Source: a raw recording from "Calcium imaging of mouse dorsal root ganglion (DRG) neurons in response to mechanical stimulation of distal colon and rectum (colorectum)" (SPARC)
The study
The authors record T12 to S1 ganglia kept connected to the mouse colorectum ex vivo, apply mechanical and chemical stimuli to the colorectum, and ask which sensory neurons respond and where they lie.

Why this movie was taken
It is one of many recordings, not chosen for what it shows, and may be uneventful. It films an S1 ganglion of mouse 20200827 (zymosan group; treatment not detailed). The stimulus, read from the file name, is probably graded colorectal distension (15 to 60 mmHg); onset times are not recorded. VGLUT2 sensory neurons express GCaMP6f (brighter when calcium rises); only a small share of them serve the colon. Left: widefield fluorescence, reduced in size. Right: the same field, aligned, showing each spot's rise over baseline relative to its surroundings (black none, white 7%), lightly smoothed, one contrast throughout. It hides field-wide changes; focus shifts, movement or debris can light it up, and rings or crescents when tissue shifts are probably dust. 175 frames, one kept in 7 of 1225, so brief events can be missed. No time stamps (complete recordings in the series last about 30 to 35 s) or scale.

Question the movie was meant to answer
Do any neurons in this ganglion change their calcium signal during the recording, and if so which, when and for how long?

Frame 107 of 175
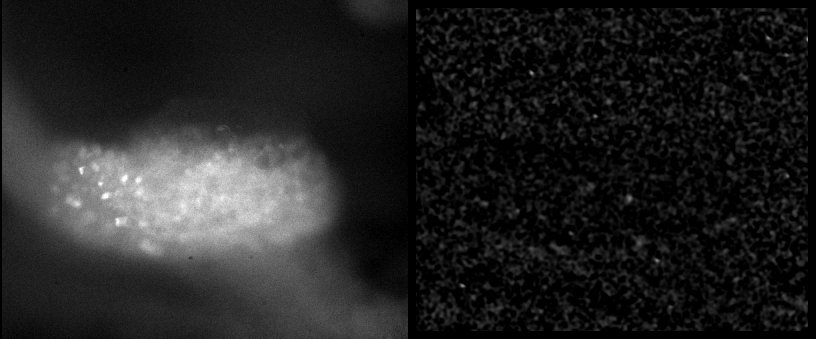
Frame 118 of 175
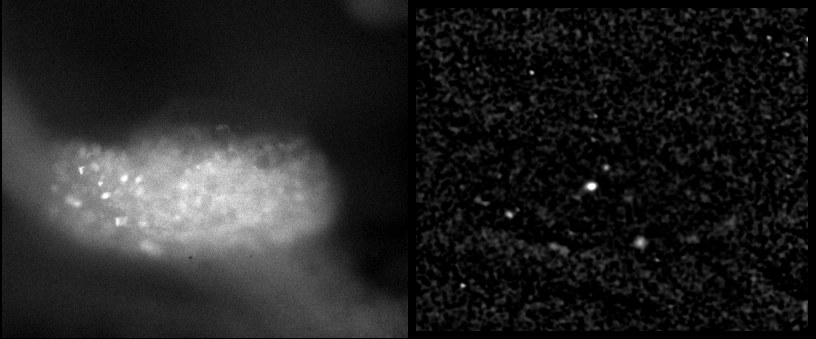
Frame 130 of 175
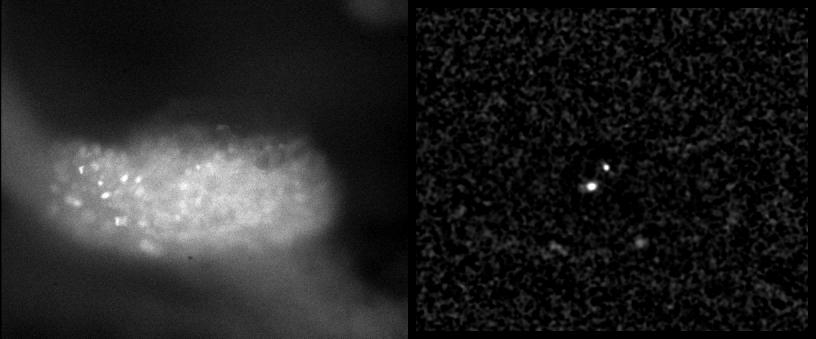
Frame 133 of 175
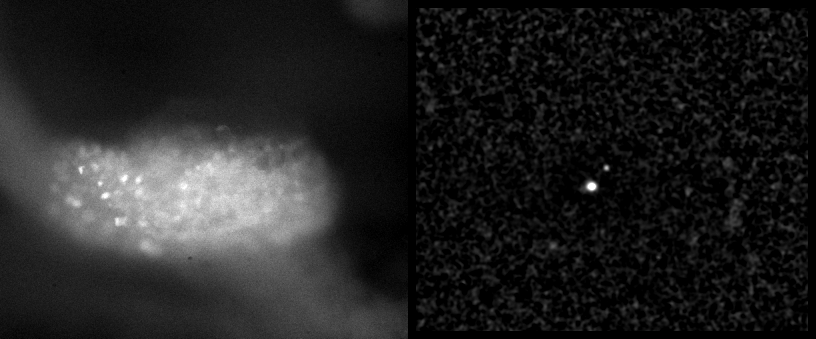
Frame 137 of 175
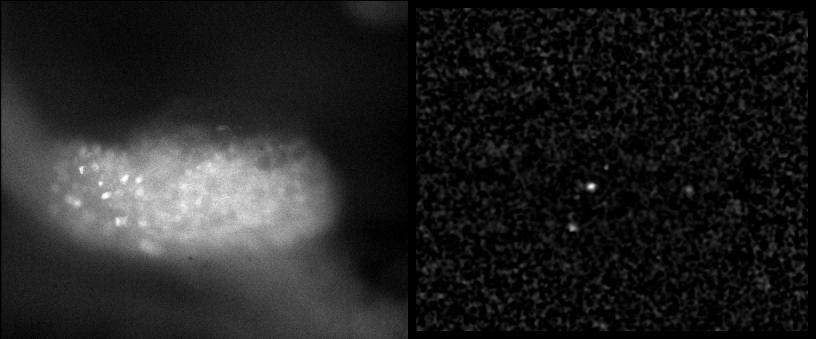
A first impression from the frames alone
One soma ramps slowly through the last inferred distension step, sags, and peaks again just after the tissue relaxes. In the frames this soma is weak at 107 to 110, at the map's ceiling by 118, still there at 133, and nearly clear at 144. The notes read about 14% above baseline in the raw fluorescence, with a sag near 125 to 130 and a renewed rise to its highest level at about 132. It is established that one spike's GCaMP6f signal fades in 1 to 2 s, so about 7 s needs repeated firing. The ramp is much slower than the tissue jump, and the bout outlasts the displacement. By inference this is a high-threshold or slowly recruited afferent with after-discharge, possibly sensitised by zymosan. The re-peak after release is not what a simple slowly adapting stretch response predicts. One bout in one cell could still be chance.

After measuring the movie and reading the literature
Gut-stretch neuron response that failed to repeat
One sensory neuron brightened when the gut was probably stretched hardest and flickered up again as the tissue relaxed, but in the one other recording of the same cell it stayed nearly quiet at that step and fired one step earlier, so its firing was not reliably tied to the strongest stretch.

The test that matters came out against the first interpretation. In a second recording of this ganglion, with the same displacement steps, the same soma (within 0.6 pixel) is almost silent at the largest step, apart from about 4% at 107-108, and fires during the step before, fading before that step ends. The first reader named this as a refutation. So the strong response to the largest step holds in 1 of 2 recordings, and the ramp, sag and re-peak in one.

The observation itself stands. In the main movie this mid-ganglion neuron is flat until about frame 106, climbs to nearly 14% by 123-125, dips to 10% at 129, returns to 14% at 131-133 and is gone by about 147. None of 92 other spots shows such a rise or re-peak, and the footprint stays in place. The cell also brightened about 5% at 63-68.

The steps can be recovered because dust moves within the deposited, apparently pre-aligned stack: four displacements, the last and largest from 105 to 130. The published protocol is four 5-s steps of 15 to 60 mmHg, so this is probably 60 mmHg; that match is inference.

The ramp does not show slow recruitment. Its rise constant (8.3+/-2.2 frames) matches the decay constant (6.9+/-0.4) within error, as expected if steady firing switched on and the indicator built up. The after-discharge is short: a re-peak 1-4 frames after relaxation, then one exponential decay. The sag was picked after seeing the trace.

Is it distension? Both strong bouts of this cell begin 0-4 frames after a step, about a 1% coincidence if the cell had not been chosen for its activity. Across active spots, onset near a step is above chance in the main movie (10 of 27) but not in Lyr2 (3 of 15). Ten of 42 bouts start outside any step. Ongoing firing is therefore a serious rival, as are two overlapping cells at different depths.

Seen: the bout, the re-peak, the steps, the failure to repeat. Untested: spikes, pressure, colon origin, mechanism and any effect of zymosan.

The nearest paper, PMC6513768, describes step-evoked somatic responses and high-threshold afferents. I found neither a release re-peak nor a cell changing its effective step in the passages read; figures could not be viewed. Run-down of colonic afferents and spontaneous firing in inflammation are known. What remains is a caution from one cell: a threshold class assigned from one pass may not hold. Repeated steps with logged pressure would settle it.

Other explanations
1. Ongoing or irregular firing that coincided with the step, about 0.35. FOR: this soma fires at another step in Lyr2 and around a release in the main movie; 5 of 27 bouts in the main movie and 5 of 15 in Lyr2 begin outside any step (for example y228 x164 at 136-164). AGAINST: 2 of 2 strong bouts of this cell begin 0-4 frames after a step.
2. Driven by colon contraction, bath flow or another pelvic target, about 0.1. FOR: post-release firing, variable timing. AGAINST: nothing; untestable here.
3. Slowly recruited high-threshold afferent with after-discharge (first reader), about 0.05. FOR: largest step only, in this movie. AGAINST: near silence at the same step in Lyr2; rise no slower than decay; tail after 132 mostly sensor decay.
4. Motion, focus or dust, below 0.03 for the bout, about 0.1 for the sag alone. FOR: dust spots light exactly in step 4, focus improves, and many other spots brighten mildly in step 4 in both movies; this cell's step-time noise (1.54) exceeds that of other spots (0.90). AGAINST: dust is square-topped and ends at 129-130 while the cell does not; footprint fixed; Lyr2 has the same displacement and no rise.
5. Two overlapping cells at different depths explain main v Lyr2, about 0.1. Centroids agree to 0.6 px; depth unknown. This would void the repeat test.

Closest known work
NEAREST: PMC6513768 (opened): same lab, similar preparation, same indicator and 5-s graded steps; Fig 3B by caption shows GCaMP6f responses to graded distension; HT-muscular cells are defined as responding only at 30-60 mmHg; S1 cells included. Same: distension-step response in a DRG soma. Left as new, in one cell: a re-peak at release and a different effective step in a second recording.
PMC7991386 (opened): as above, adds frequency and duration of transients.
PMC4220011 (opened in part): mouse colonic afferent responses run down with repeated phasic distension, more so without NaV1.9; not soma imaging.
PMC11017743 (opened in part): spontaneous DRG calcium activity in inflammatory pain models; supports rival 1; GCaMP6s, L4.
PMC3791392 (opened in part): maintained stretch gives ongoing calcium discharge in colon afferent endings; not somata.
PMC13254814 (opened in part): bladder afferent classes; no passage on after-discharge found.
PMC8953691 (opened in part): jejunal afferents respond reproducibly to repeated distension, multiunit; against expecting failures.

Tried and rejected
Whole-field registration as a displacement clock: the deposited stack is already aligned, so it shows only sub-pixel residue; dust tracking replaced it. Lyr1 and Lyr2 as simultaneous focal planes: rejected, since the same soma has different time courses and a brightness drop at 158 is in Lyr2 only. First scan of the two stacked-panel movies read the wrong area and was redone. Common sag in all spots: rejected. Lyr2 rise fit: no usable time constant. My earlier statement that both bouts start within 1-2 frames of a step was too tight and is now 0-4. Population step-locking: split result, kept as such. Could sampling or processing make it? One-in-7 sampling can hide single spikes and shape the sag, but not a 30-frame bout; temporal smoothing and clipping affect only the map, and my trace uses the left panel; the depositors' alignment leaves motion residue, tested with 92 spots.

